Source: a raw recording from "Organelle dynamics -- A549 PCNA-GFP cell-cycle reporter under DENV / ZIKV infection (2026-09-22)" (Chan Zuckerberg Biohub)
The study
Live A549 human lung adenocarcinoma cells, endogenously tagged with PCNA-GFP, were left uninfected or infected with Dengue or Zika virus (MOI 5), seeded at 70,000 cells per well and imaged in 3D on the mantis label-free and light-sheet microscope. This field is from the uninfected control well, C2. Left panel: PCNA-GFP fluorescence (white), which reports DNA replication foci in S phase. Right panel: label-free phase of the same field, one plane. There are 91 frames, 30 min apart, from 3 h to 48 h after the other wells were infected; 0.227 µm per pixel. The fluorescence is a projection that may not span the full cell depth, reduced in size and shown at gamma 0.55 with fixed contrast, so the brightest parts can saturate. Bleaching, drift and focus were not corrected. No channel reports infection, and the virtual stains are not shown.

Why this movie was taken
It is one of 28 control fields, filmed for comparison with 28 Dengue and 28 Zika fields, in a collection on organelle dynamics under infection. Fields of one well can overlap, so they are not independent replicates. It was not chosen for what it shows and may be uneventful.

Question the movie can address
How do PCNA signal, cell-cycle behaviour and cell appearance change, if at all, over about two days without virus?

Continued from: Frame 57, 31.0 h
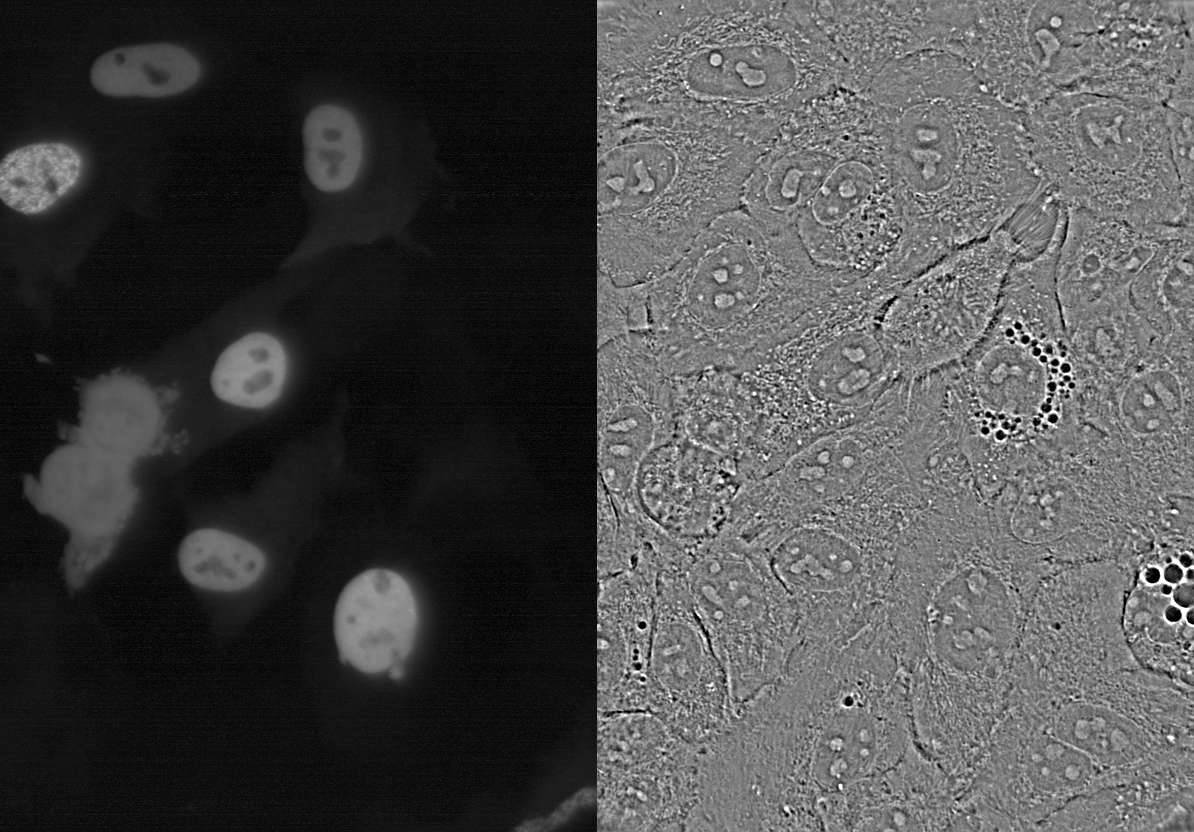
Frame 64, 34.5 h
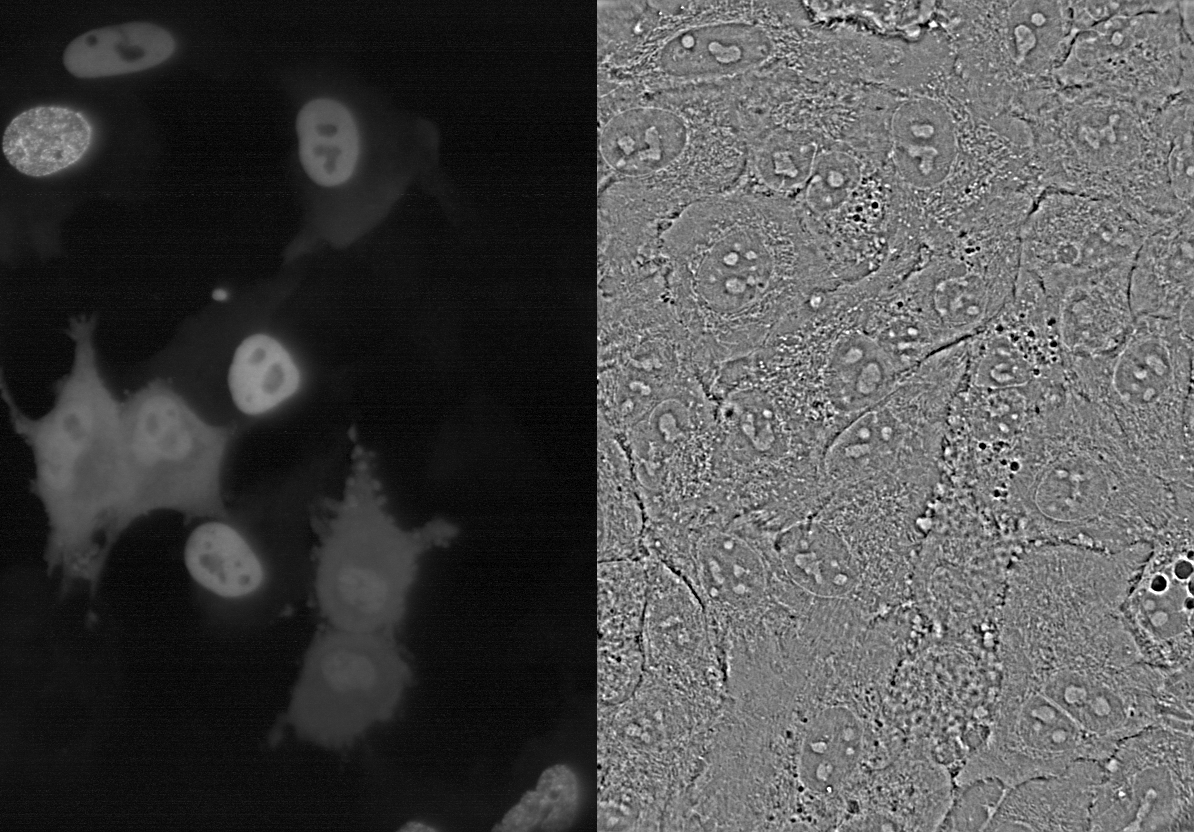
The formerly lobed nucleus divides about 6 h after its coarse foci disappeared, so its buds and long S phase did not prevent mitosis. At 33.0 h its cell margin retracts. By 33.5 h the nucleus is round and its dark nucleoli have faded while PCNA stays nuclear, fitting prophase. At 34.0 h PCNA fills a round cell trailing beaded retraction fibres, so the envelope has opened; by 34.5 h two daughters already show nuclei brighter than cytoplasm. The bud can no longer be followed, so its DNA may have rejoined either nucleus or remain unresolved.

The vacuolated cell also divides: it rounds at 32.0 h, and by 33.0 h vacuoles surround two nuclei, probably shared between daughters. Its neighbour, compact and blebbing at 31.5 h, respreads afterward, supporting the suspected mitosis.

The daughters from 30.5 h flatten and rebuild nucleoli, but much PCNA remains cytoplasmic after 4 h, slower clearance than in the first pair. The left-margin nucleus is still replicating after about 7 h.

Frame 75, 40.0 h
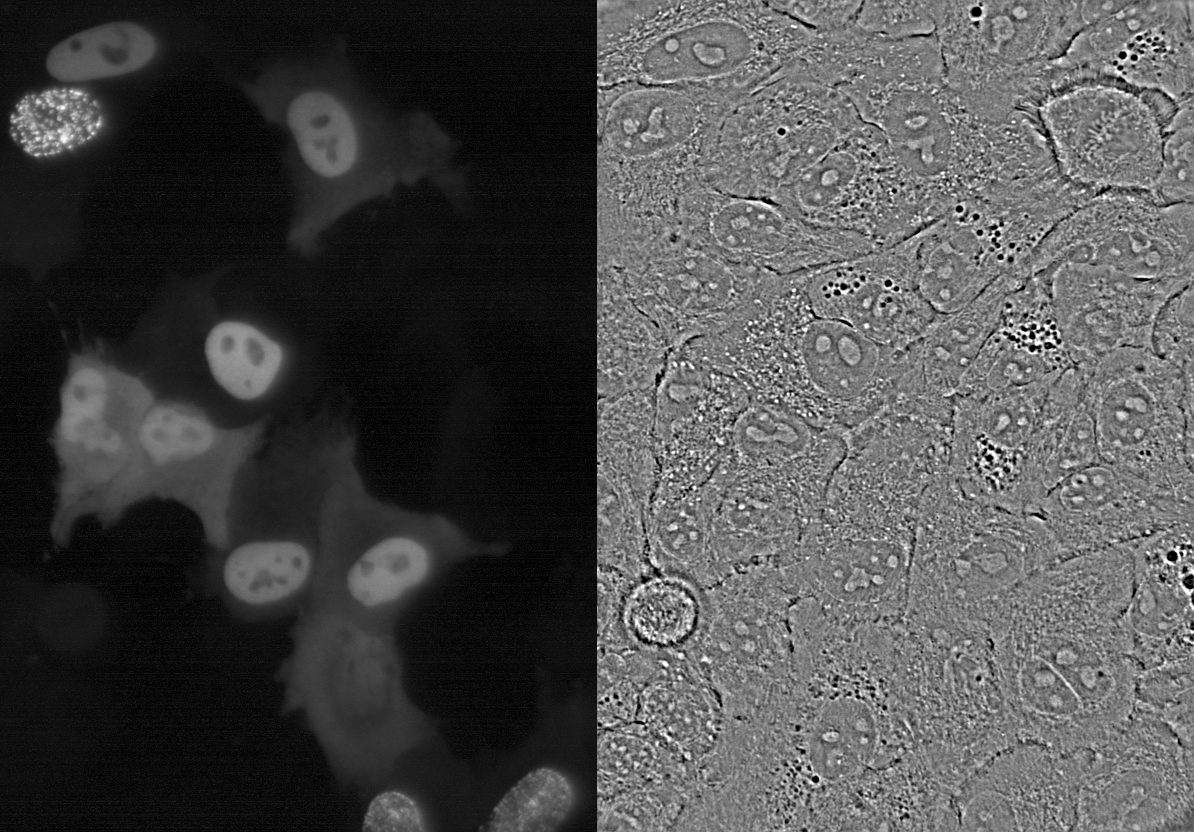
The daughters of the lobed cell diverge. Both concentrate PCNA at 35.5 h, and the lower nucleus folds from 36.5 h yet goes on importing, reaching about three times its cytoplasm by 38.0 h and holding that until 39.0 h. By 39.5 h its PCNA has spilled out to nearly the cytoplasmic level. The cell stays flat, so mitosis is unlikely. A loss within 30 min, with the cytoplasm brightening, points to envelope rupture rather than failing import, perhaps reflecting damage inherited from the budded parent. Its sister keeps a smooth, brightening nucleus. The parent's mitosis therefore did not guarantee two healthy daughters.

The earlier pair still has abundant cytoplasmic PCNA 9.5 h after separation, with one nucleus bilobed and the other wrinkled, so weak import or a leaky envelope now seems likelier than simple delay.

The left-margin nucleus shifts from fine foci to brighter, separate clusters and a dimmer nucleoplasm by 40.0 h, suggesting mid-to-late S after about 12.5 h. The right-hand lower-edge daughter, about 11 h into S phase, has recovered an oval outline with its foci; a second nucleus with foci, in view beside it since 33.0 h, is probably its sister.

PCNA-poor cells keep dividing: one at the lower left shows a metaphase-like band at 38.0 h and a blebbing pair at 39.0 h, and two more cells are rounding at 40.0 h.

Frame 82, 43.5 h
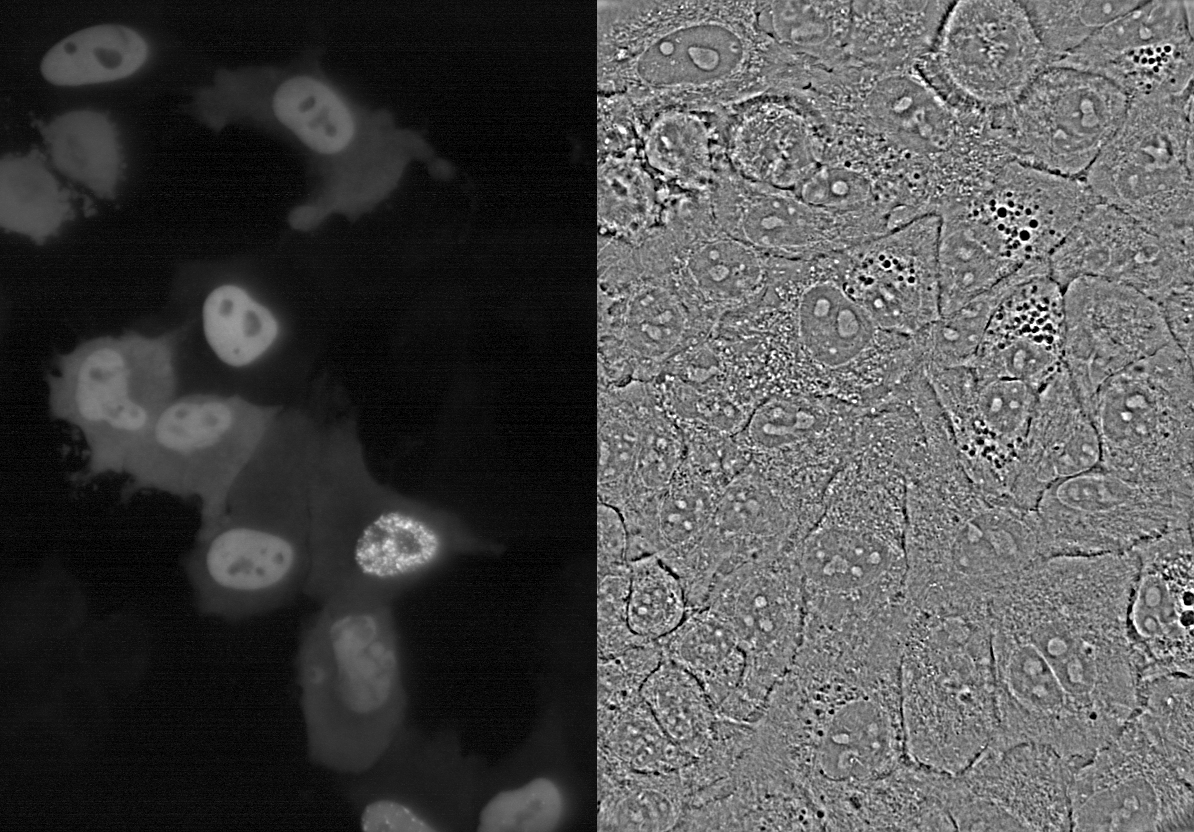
The left-margin cell completes S phase and divides. Its PCNA gathers into fewer, larger clusters at 40.5 h and is smooth by 41.0 h, so visible replication lasted about 13.5 h. Its envelope has opened by 43.0 h, when PCNA fills an angular cell, and two daughters with frayed edges are separate at 43.5 h. G2 thus took only about 2 h, against nearly 10 h and about 6 h in the first two S-phase cells and 1.5 h in the lower-edge parent.

The ragged nucleus's sister loads PCNA abruptly into coarse foci at 43.0 h, as its lobed parent did, so it enters S phase after a G1 of about 8.5 h. The smooth nucleus beside it, a daughter of the 5.5 h division, shows no foci 38 h after birth and has probably left the cycle, at least for now. The right-hand lower-edge daughter loses its foci by 43.5 h after 14.5 h of replication, while its probable sister retains a few.

The ragged nucleus regains PCNA from 42.0 to 42.5 h, about 3 h after losing it, so its envelope has probably resealed and import resumed. A small PCNA-positive body appears beside it, probably a micronucleus. The older leaky pair keeps much cytoplasmic PCNA. PCNA-poor cells continue rounding, so this now-confluent sheet still proliferates.

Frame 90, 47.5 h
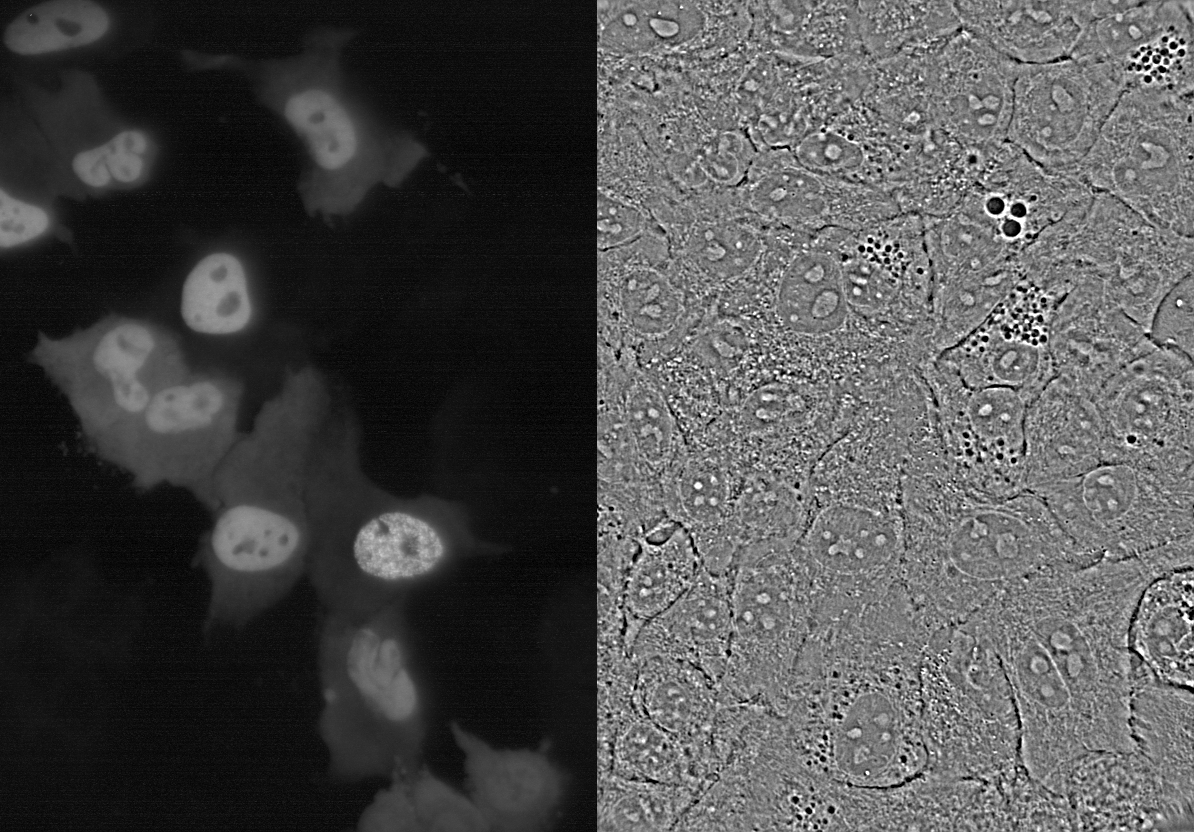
The left-margin daughters rebuild their nuclei quickly but unequally. PCNA is nuclear again by 44.0 h. One daughter's nucleus is already indented then, dumbbell-shaped by 44.5 h and multilobed from about 46.0 h, while the sister's looks smooth, although it is partly out of view. Lobing this soon after division suggests uneven chromosome segregation or envelope assembly, yet cytoplasmic PCNA still falls, so abnormal shape does not by itself mean failed import. The older pair, about 17 h after separation, keeps abundant cytoplasmic PCNA and misshapen nuclei. The ragged nucleus stays folded but holds its recovered PCNA.

The newly replicating nucleus widens as its coarse foci become finer and more even, repeating the lobed parent's early-S sequence.

At the lower edge, the right-hand daughter's PCNA fills an angular body at 46.0 h. By 46.5 h its probable sister has rounded up too, and a dim chromosome band crosses the right-hand cell at metaphase; by 47.0 h blebbing bodies show that both are dividing, after G2 of about 2.5 h each. Born at 19.5 h, the right-hand daughter has thus completed a whole cycle in about 27 h: G1 about 9.5 h, S 14.5 h, then G2.

One vacuole cluster coalesces into three large vacuoles, probably by fusion. Replication, division and nuclear abnormalities thus coexist without virus.

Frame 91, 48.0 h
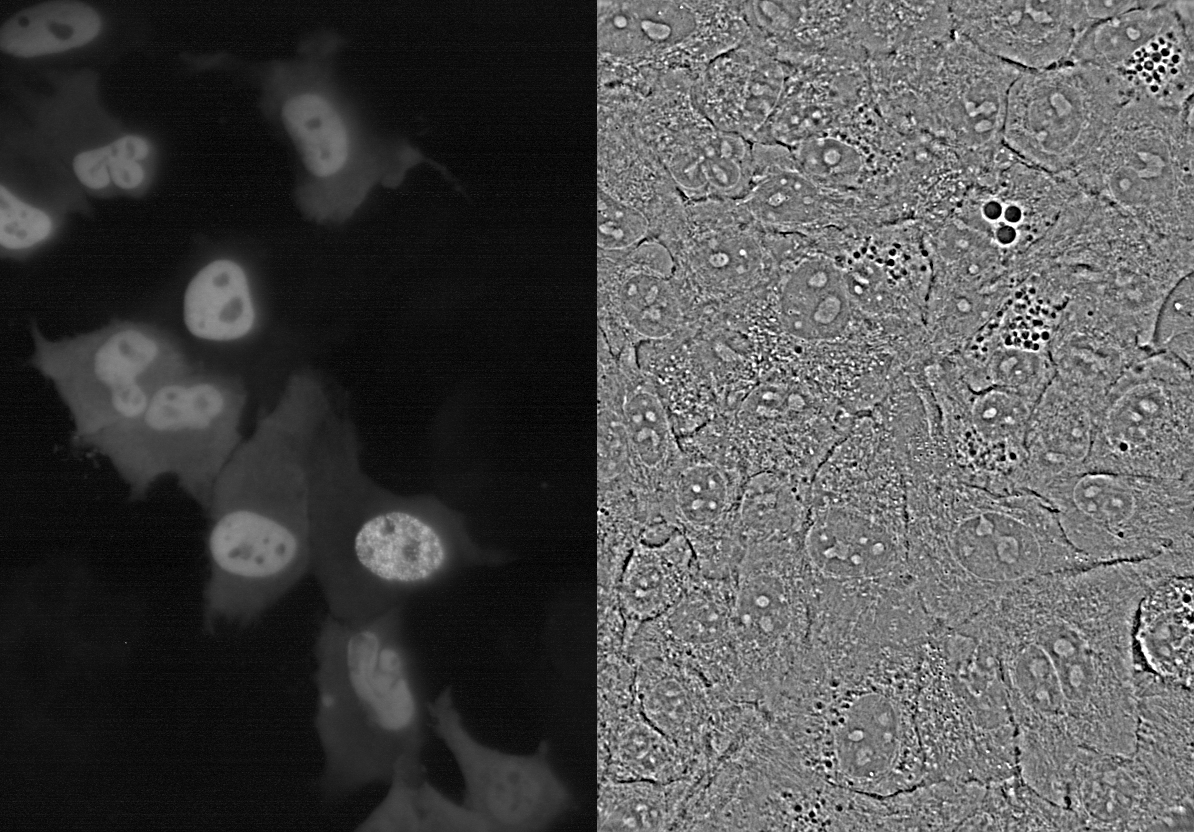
The right-hand lower-edge cell is leaving mitosis. It flattens and extends a tapering process toward the ragged cell, while a faint nuclear outline with PCNA slightly above cytoplasmic level appears within it. Its envelope is probably re-forming and import restarting, which supports the completed division inferred at 47.5 h. The other bodies are too close to the field edge to stage or pair as sisters.

The multilobed left-margin daughter keeps its deep clefts and nuclear PCNA, so its envelope still holds a working barrier despite the distortion. The older leaky pair stays misshapen with abundant cytoplasmic PCNA, and its boundary is too indistinct to exclude overlap or a shared cytoplasm. The replicating nucleus keeps dense, fine foci 5 h after they appeared, consistent with early S. Its smooth neighbour and that neighbour's sister, both born at 5.5 h, still have no foci after 42.5 h, a prolonged G0/G1-like state. A549 cells are known to enter a p21-dependent quiescence (PMC11876327), but nothing here reports p21.

The uninfected baseline is therefore a confluent, still-proliferating sheet in which some cells cycle in about a day and others stop, S and G2 lengths vary widely, and vacuoles, lobed nuclei and cytoplasmic PCNA all arise without virus.

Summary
PCNA clamps load onto replicating DNA, return to the nucleoplasm after S phase, disperse when mitosis opens the nuclear envelope, and are re-imported by daughters. These uninfected A549 cells repeat that cycle asynchronously. A bright G2 cell divided by 5.5 h, and both its daughters then stayed smooth, without foci, to 48 h. Four lines were followed from visible foci to division:

- The upper cell replicated from about 4.5 to 20 h and divided at 30.5 h.
- The lobed, budded cell replicated from 8.5 to 27.5 h and divided by 34.5 h.
- The left-margin cell replicated from about 27.5 to 41 h and divided by 43.5 h.
- The lower-edge cell, already replicating at 3.0 h, finished at 17.5 h and divided at 19.5 h. One daughter replicated from about 29 to 43.5 h and was in mitosis by 46 to 46.5 h, a whole cycle of about 27 h.

PCNA usually passed from abrupt, dense foci through a finer pattern to rim-associated and larger clusters before becoming smooth. All four parents gave at least one misshapen daughter nucleus; one pair stayed leaky, and one folded nucleus abruptly lost and later regained PCNA. PCNA-poor cells also divided throughout. Cells rounded on retraction fibres, respread and migrated, while advancing margins covered the gap by 26 h. Vacuoles accumulated in some cells without preventing attachment or, in one heavily vacuolated cell, division.

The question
The movie answers this partly. Cycling clearly continues without virus: foci are present at 3.0, 11.5, 20.5, 31.0 and 48.0 h, and divisions occur from about 4 to 47 h. Visible S phase lasted roughly 13.5–19 h and G2 about 1.5–10 h, with no demonstrated trend; G1 was 8.5–9.5 h in two daughters but exceeded 42 h in two others. Appearance does change: the open sheet at 3.0 h is confluent by 31.0 h, vacuolated cells increase, and by 48.0 h several nuclei are misshapen, some with abundant cytoplasmic PCNA. Two other fields of the same well also show vacuole-filled cells and irregular nuclei. Few cells carry strong PCNA-GFP, cells enter and leave the field, and uncorrected bleaching limits intensity comparisons. One field cannot give population rates or show which changes Dengue or Zika would alter.

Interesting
1. Daughters took opposite paths. Two born at 5.5 h never replicated, while others entered S within 10 h. A549 cells can enter p21-dependent quiescence (PMC11876327), but this movie does not report it. The difference is clear in a few cells only; p21 or CDK2-activity reporters would test the cause.

2. Misshapen daughters followed four of the five PCNA-bright divisions whose daughter nuclei could be followed, yet a bilobed one replicated and divided. The folded nucleus emptied within 30 min at 39.5 h and recovered about 3 h later, which favours envelope rupture and repair. Under-replicated DNA, missegregation, light exposure or tagging could underlie the shapes. Lamin, cGAS and 53BP1 imaging, with untagged and low-light controls, would test them.

3. At least three nuclei loaded PCNA into coarse foci within 30–60 min (4.5, 8.5 and 43.0 h), then showed finer, more even foci. This could mark synchronous firing of clustered origins or replication stress. I am fairly sure of the sequence, but not of the cause. EdU pulses with RPA and γH2AX staining, and faster imaging, would separate them.

4. Vacuoles enlarged, coalesced and persisted through a division, and one large vacuole shrank just before its cell rounded. This and their low phase signal suggest fluid-filled endosomes or macropinosomes; identity is only probable. Dextran uptake, LAMP1 and lipid-droplet stains would test this.

